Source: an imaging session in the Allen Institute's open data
# Four in five inhibitory cells in this visual cortex prefer an empty screen

Halfway through this recording the moving stripes stopped, and the mouse faced a plain grey screen for six minutes. Within about three seconds most of the inhibitory neurons in its primary visual cortex became far more active, and they stayed so until the stripes returned. The mouse was sitting still for most of that time.

Inhibition is usually pictured as growing with sensory input, so that it keeps excitation in check. Here only about one inhibitory cell in nine was clearly excited by strong patterns. The large majority were held down by them. How firmly they were held depended on the speed of the pattern and on whether the mouse was running.

## The circuit and the experiment

Cortical inhibitory cells come in several families. Parvalbumin cells inhibit the cell bodies of excitatory neurons. Somatostatin cells inhibit their dendrites, and also inhibit other inhibitory cells. VIP cells mainly inhibit somatostatin cells. Layer 1, just under the brain's surface, has further types, including neurogliaform cells. Because the families inhibit one another, a stimulus can raise one kind of inhibition while it removes another.

This seven-month-old male mouse carried the calcium indicator jGCaMP8s in inhibitory neurons of all families, with no label to tell them apart. Every family name given to a cell below is therefore a guess. The Allen Institute imaged eight planes, each 400 µm across, from 31 to 358 µm deep. That spans layer 1 to roughly the top of layer 4. Each plane was sampled 9.5 times a second for 63 minutes. There were 560 cell bodies once possible duplicates were set aside.

The head-fixed mouse had no task. It was free to run on a disc and did so 12% of the time. It saw 1,092 drifting gratings in eight directions, each lasting two seconds and followed by one second of grey. Some blocks varied contrast from 5% to 80% at one cycle per second. Others varied the drift rate from 1 to 15 cycles per second at 80% contrast. On 28 scattered trials the grating was left out.

The logged stimulus times ran 20 seconds ahead of the cells' responses and were shifted to match. Contrast, speed and direction labels were inferred from the trial codes and the orderly responses to them. Activity is given as the percentage change in fluorescence from a cell's baseline (ΔF/F). Responses refer to the last second of a grating, with the mouse at rest unless stated.

## 1. Gratings hold most inhibitory cells down

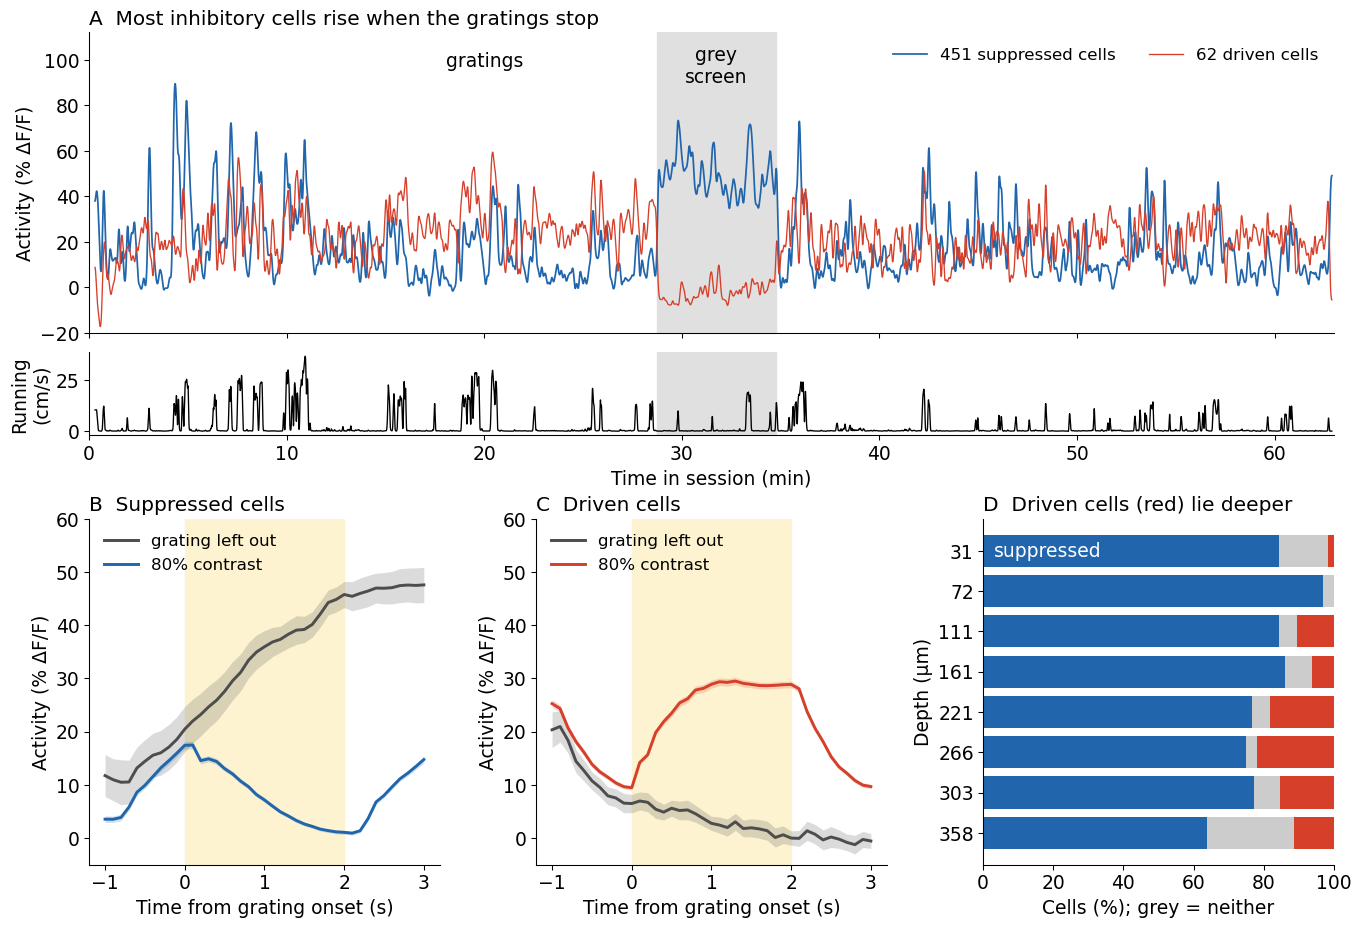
Compared with trials on which the grating was left out, high-contrast gratings suppressed 451 of the 560 cells (81%) and drove 62 (11%). The suppressed cells averaged 40% ΔF/F without a grating and 3% with one (panel B). The driven cells went the other way, from 2% to 29% (panel C). Suppression was the rule at every depth, from 91% of cells in the two planes in and around layer 1 to 64% in the deepest. Only one of the 123 cells in those two upper planes was driven, against 18% of cells between 221 and 303 µm (panel D).

The long grey screen gave an independent test (panel A). At rest, the whole population averaged 38% on grey and 12% across the grating blocks. It was still at 35% in the sixth minute, so this was no brief rebound. Arousal or earlier stimulation may have added to it, however. In eight still seconds before the session's first grating, with the screen presumably blank, the suppressed cells averaged at most 25%, against 46% on the long grey screen.

Slow drift cannot explain the suppression, because the omitted gratings were scattered through the hour. Each cell's response repeated between the two halves of the session (correlation 0.91 across cells). Subtracting all the glow from the surrounding tissue still left 411 cells suppressed. A general darkening of the tissue would not make cells in the same plane move in opposite directions.

Hardly any cell ignored the screen. Only one dim, deep cell showed no detectable visual effect. Of the 47 cells that were neither suppressed nor driven on average, 35 distinguished between differently angled gratings, as did 43% of the suppressed cells. What mattered was the orientation of the stripes: only about 1% of suppressed cells told opposite directions of motion apart.

Other work has shown that strong gratings suppress VIP cells (Millman et al., eLife 2020), and also the small Sncg family and some of the Lamp5 family, which includes neurogliaform cells (Bugeon et al., Nature 2022). But the second study, which used briefer gratings of limited size, found parvalbumin and somatostatin cells almost always excited when they responded, and VIP cells more often excited than suppressed. The surprise here is the extent. Three quarters of the cells at 220 to 300 µm were suppressed, at depths where parvalbumin cells should be common. One possibility is that a wide, sustained pattern lowers the activity of the whole local network, so that many inhibitory cells lose their excitation. Excitatory cells were not recorded, so this remains a guess.

## 2. The driven minority forms a slow team and a fast team

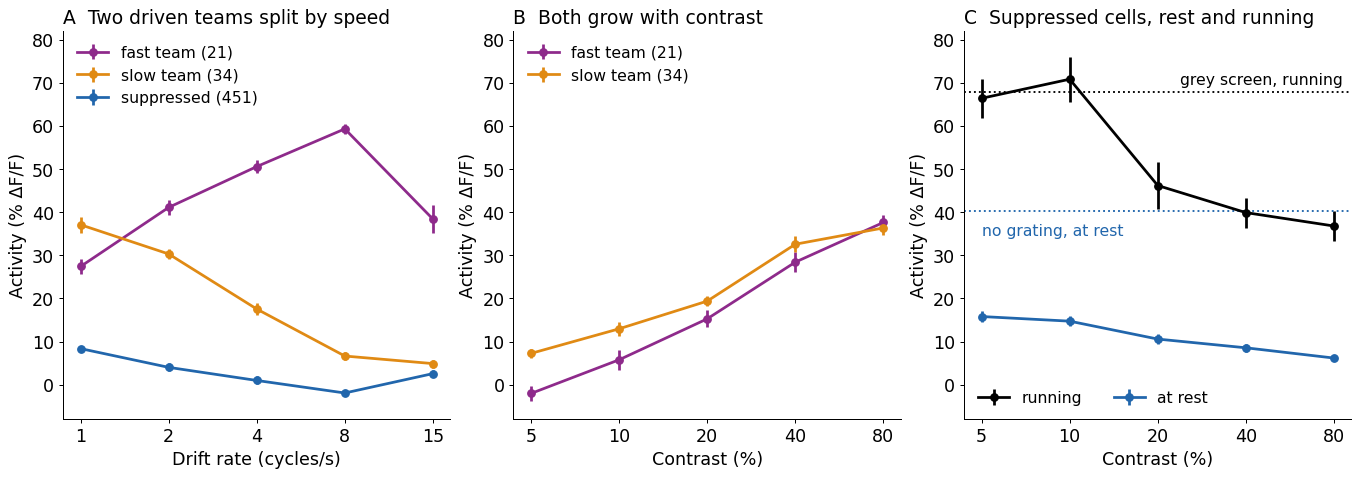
The driven cells disagreed about speed (panel A). Thirty-four responded more at one cycle per second than at eight, falling from 37% to 7%. Twenty-one did the reverse, rising from 27% to 59%. Both teams grew steadily with contrast (panel B). Each driven cell's speed preference repeated between halves of the session (correlation 0.94).

The teams differed in more than tuning. All 21 fast cells lay at 221 µm or deeper, whereas 11 of the 34 slow cells lay higher. They also tended to keep their own company on the grey screen, with no pattern to sort them. Spontaneous activity correlated at 0.19 between fast cells and 0.15 between slow cells, against 0.09 across teams. These pairs lay in different planes and more than 50 µm apart sideways, so shared light is an unlikely cause. The teams probably draw on partly different inputs.

The fast team mirrored the suppressed majority, which was lowest at eight cycles per second, just where the fast team peaked. On repeats of the same grating, a stronger fast-team response went with lower activity in the majority (correlation −0.25). The driven cells as a whole opposed the suppressed cells of the two upper planes (−0.30) but not those of the two deepest (+0.08). These links turn positive if the shared background glow is left in, so they are weaker evidence than the tuning.

Somatostatin cells are the natural candidates for at least some of the driven cells. They prefer high contrast (Millman et al. 2020), and in auditory cortex they suppress layer 1 inhibitory cells more as a sound grows louder (Abs et al., Neuron 2018). The two teams might be two somatostatin types, or one might be parvalbumin cells.

## 3. A very faint grating is enough, unless the mouse runs

At rest, a grating of only 5% contrast held the suppressed group at 16%, compared with 6% at the highest contrast and 40% without a grating (panel C above). The fairest yardstick is the 12 omissions that followed equally slow gratings, when the group reached 33%. By that measure one sixteenth of the contrast produced about 60% of the effect, detectable in about 240 cells. The faint grating worked by blocking recovery from the previous one. Only 21 cells fell below their level just before it began, and 122 rose somewhat.

This counts against the simplest circuit, in which the driven cells do all the suppressing. At 5% contrast the fast team was not recruited at all, and the slow team reached only a fifth of its full response. Something else probably restrains the majority, perhaps cells below the imaged depth or a loss of excitation.

Running changed the picture. It raised activity in 496 cells (89%) and lowered it in 26. During running, the suppressed cells reached 69% with gratings of 5–10% contrast, against 15% at rest, and the gap held in both halves of the session. That matches the 68% they reached in 21 seconds of running in front of the grey screen, although the indicator may have been near its ceiling. Strong gratings still pulled them down, to 37%. The steepest fall now came between 10% and 20% contrast.

Running lifted the driven cells from 36% to 63% with a strong, slow grating but moved them by less than two points on the long grey screen. It may thus give the majority a drive of their own while mainly amplifying the visual response of the minority. The evidence is thin, because the driven cells did rise with one run that began before the first grating.

A similar dependence on the stimulus is known for somatostatin cells (Dipoppa et al., Neuron 2018). VIP cells are known to respond to faint gratings during running, favouring front-to-back motion (Millman et al. 2020). The suppressed group here showed no shared direction preference at low contrast, though 31 running trials make a weak test.

## 4. Recovery depends on what was just seen

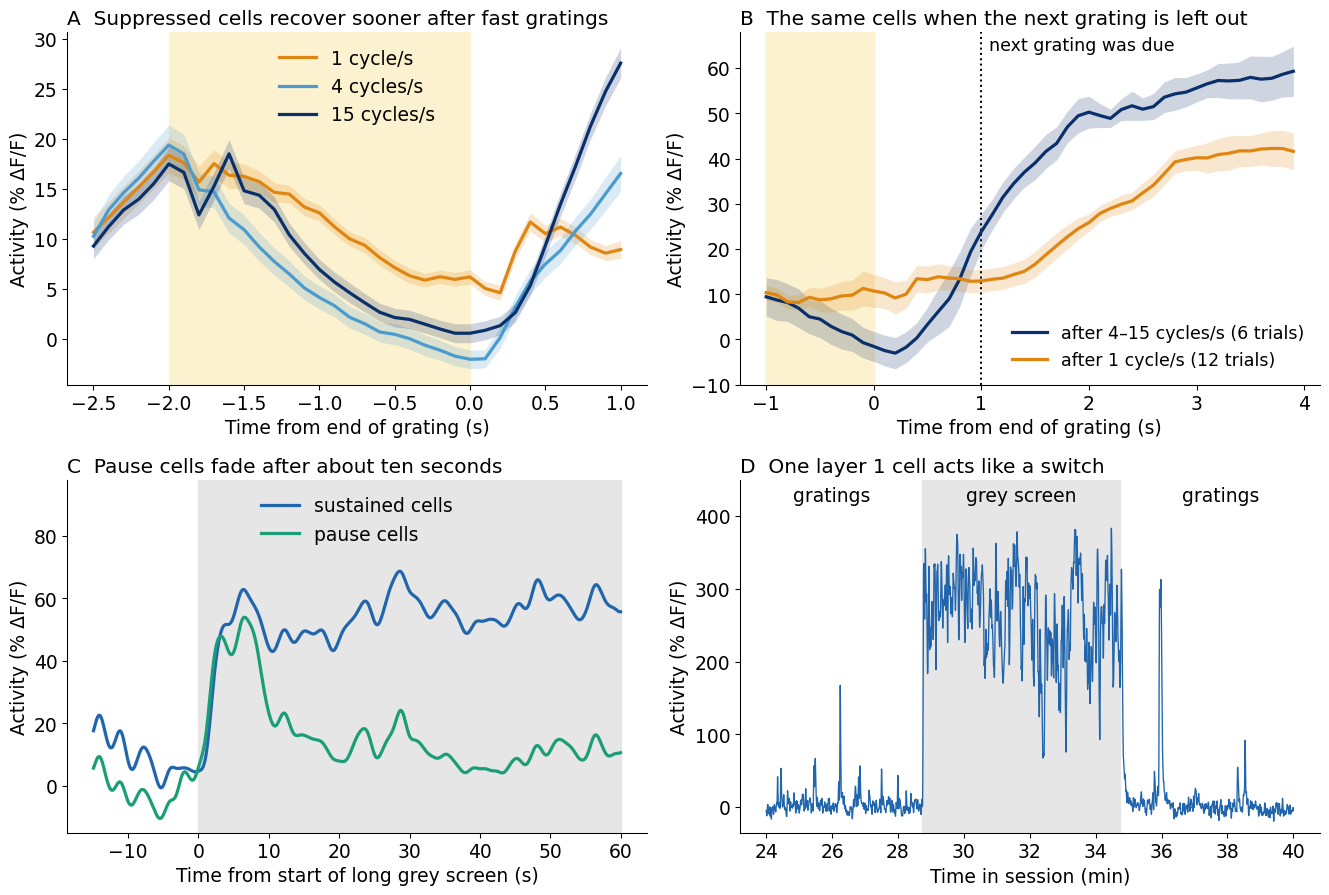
Fast gratings suppressed the majority more deeply, yet released them sooner (panel A). In the second after a grating ended, the suppressed cells gained about 2 percentage points if it had drifted at one cycle per second, 16 points after four cycles, and 23 points after eight or fifteen. They overtook their level after slow gratings, so they were not merely climbing out of a deeper hole. Of the 451 cells, 94% ended the gap higher after the fastest grating than after the slowest. The decay of the indicator cannot explain this, because the same cells followed different courses.

The end of a slow grating looked like a new visual event. It produced a dip at 0.2 seconds, a small peak at 0.4 seconds, and then a stall. A plausible guess is that slow stripes leave a brief afterimage in the retina or thalamus, which continues to act as a pattern. Fast stripes would average out and leave none.

The difference persisted when the next grating was left out (panel B). After fast gratings the cells were already climbing at about 40 points per second before it was due, and then slowed. After slow gratings they stayed flat until it was due, and only then climbed, at about 15 points per second. Ramps between stimuli are known in VIP cells (Garrett et al., eLife 2020) and can look like anticipation. Their dependence here on the previous grating suggests release from suppression, but with a fixed one-second gap the late climb could also signal the missing grating.

## 5. Some cells mark a pause, others a lasting absence

The six minutes of grey separated cells that looked alike in short gaps (panel C above). Most suppressed cells, 395 of them, rose and stayed up, averaging 52% on the long grey screen against 9% across the grating blocks.

The other 56 were less active on prolonged grey than during the grating blocks, even though strong gratings suppressed them. These pause cells reached 49% when a single grating was omitted. They reached 45% in the first seconds of the long grey screen, fell to 15% by 12 to 20 seconds, and averaged 8% over the whole period. The fade was seen only once, since there was only one long grey period, and the cells may be one end of a continuum.

Other properties set them apart, however. Of the pause cells, 73% lay above 200 µm, compared with 49% of the sustained cells. Only 52% were excited by running, compared with 96%. They also opposed the fast team more strongly from trial to trial (correlation −0.41, against −0.19). They may fire on rebound from inhibition, or receive an excitation that outlasts each pattern by several seconds.

The most extreme cells of the session were of the sustained kind, and the top three all lay in layer 1, at 31 µm. Two behaved almost like switches (panel D shows one). They averaged 255% and 236% on the grey screen, against about 10% at rest during the grating blocks. They stayed above 100% for at least 98% of the grey period, but for under 4% of resting time among gratings. Even 5% contrast kept them nearly silent. If such cells inhibit the dendritic tufts of excitatory neurons, as many layer 1 cells do, even a faint grating would lift that particular brake in a resting animal.

## 6. At rest, a grating sets the network ringing at 4 Hz

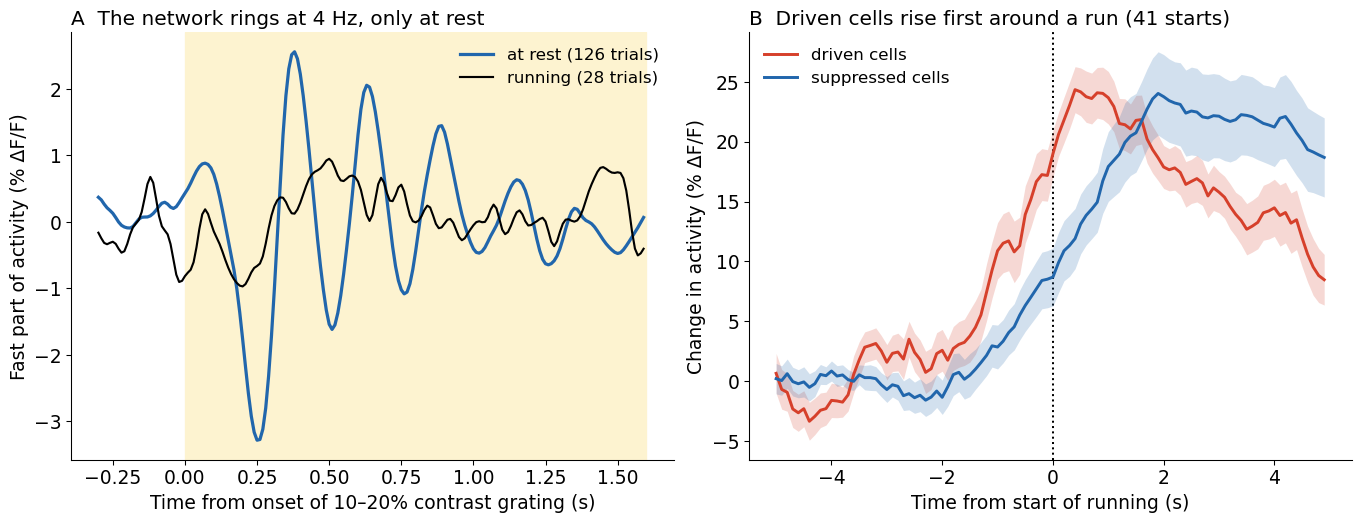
In the resting mouse, the arrival of a grating started a damped oscillation (panel A, with slow changes removed). At 10–20% contrast, population activity dipped at 0.25 seconds and then peaked at 0.38, 0.63, 0.89 and 1.15 seconds. The grating drifted at one cycle per second, so the four-per-second rhythm came from the brain. It is close to the limit of the imaging rate, but could be resolved because gratings began at varying moments within the imaging cycle.

The rhythm was small, about 2% ΔF/F at best, but widespread. It was detectable in 267 cells (48%), including about two thirds of those at 266 and 303 µm. The surrounding tissue rang too, and subtracting all its glow halved the amplitude. Even then, driven and suppressed cells rose and fell together, although their slow responses were opposite. That points to a common rhythmic input.

The ringing was strongest at 20% contrast (2.2%) and weak at 80% (0.5%). Running all but abolished it. Across contrasts of 5–40%, its amplitude fell from 1.1% to 0.1%, lower than in any of 2,000 equally small samples of resting trials. Brain motion or stray screen light would not be expected to vanish during running.

Visually evoked rhythms near 5 Hz are known in mouse visual cortex and have been linked to familiar stimuli (Gao et al., Journal of Neuroscience 2021). Here the amplitude pooled over these contrasts was about the same in both halves of the session. A loop between thalamus and cortex that resonates during quiet wakefulness is a likely source, but the thalamus was not recorded.

## 7. Driven cells rise before a run, but so does fidgeting

Across 41 starts of running during the grating blocks, both groups began to climb beforehand, but the driven cells led (panel B above). With the average visual response removed, they reached half their peak about 0.65 seconds before the run began. The suppressed cells did so about 0.35 seconds after it began. The lead was one second, with a 95% interval of 0.5 to 1.7 seconds. Slower calcium signals in the suppressed cells could account for part of it.

This looks like preparation for movement, but the disc suggests a plainer reading. The mouse often shifted slightly before setting off, and the early rise grew with the size of those shifts (rank correlation 0.64). It was 20 percentage points before the more restless half of the starts, and an unreliable 6 points before the quieter half. It was absent before the five cleanest starts. The driven cells probably follow the first stirrings of movement or arousal, and this session gives no firm evidence that they predict a run.

## What this adds up to

In this mouse, a visual pattern changed which inhibitory cells were active. On the long grey screen, a broad population reaching up into layer 1 was continuously busy. A pattern quietened it and recruited a small, deeper set of cells divided by speed. Running let the broad population escape from faint patterns, and it removed the resting rhythm.

One practical consequence is that a second of grey between stimuli was no true baseline. Most of these cells were then still far below their activity on a lasting grey screen.

These results come from one column of cortex in one animal. Arousal without movement was not measured. Calcium signals may also under-report fast-firing cells and brief responses, so 81% of cells does not mean 81% of the inhibition that excitatory neurons receive. Molecular identification of these same cells would show whether the fast team, the slow team and the pause cells are distinct types.

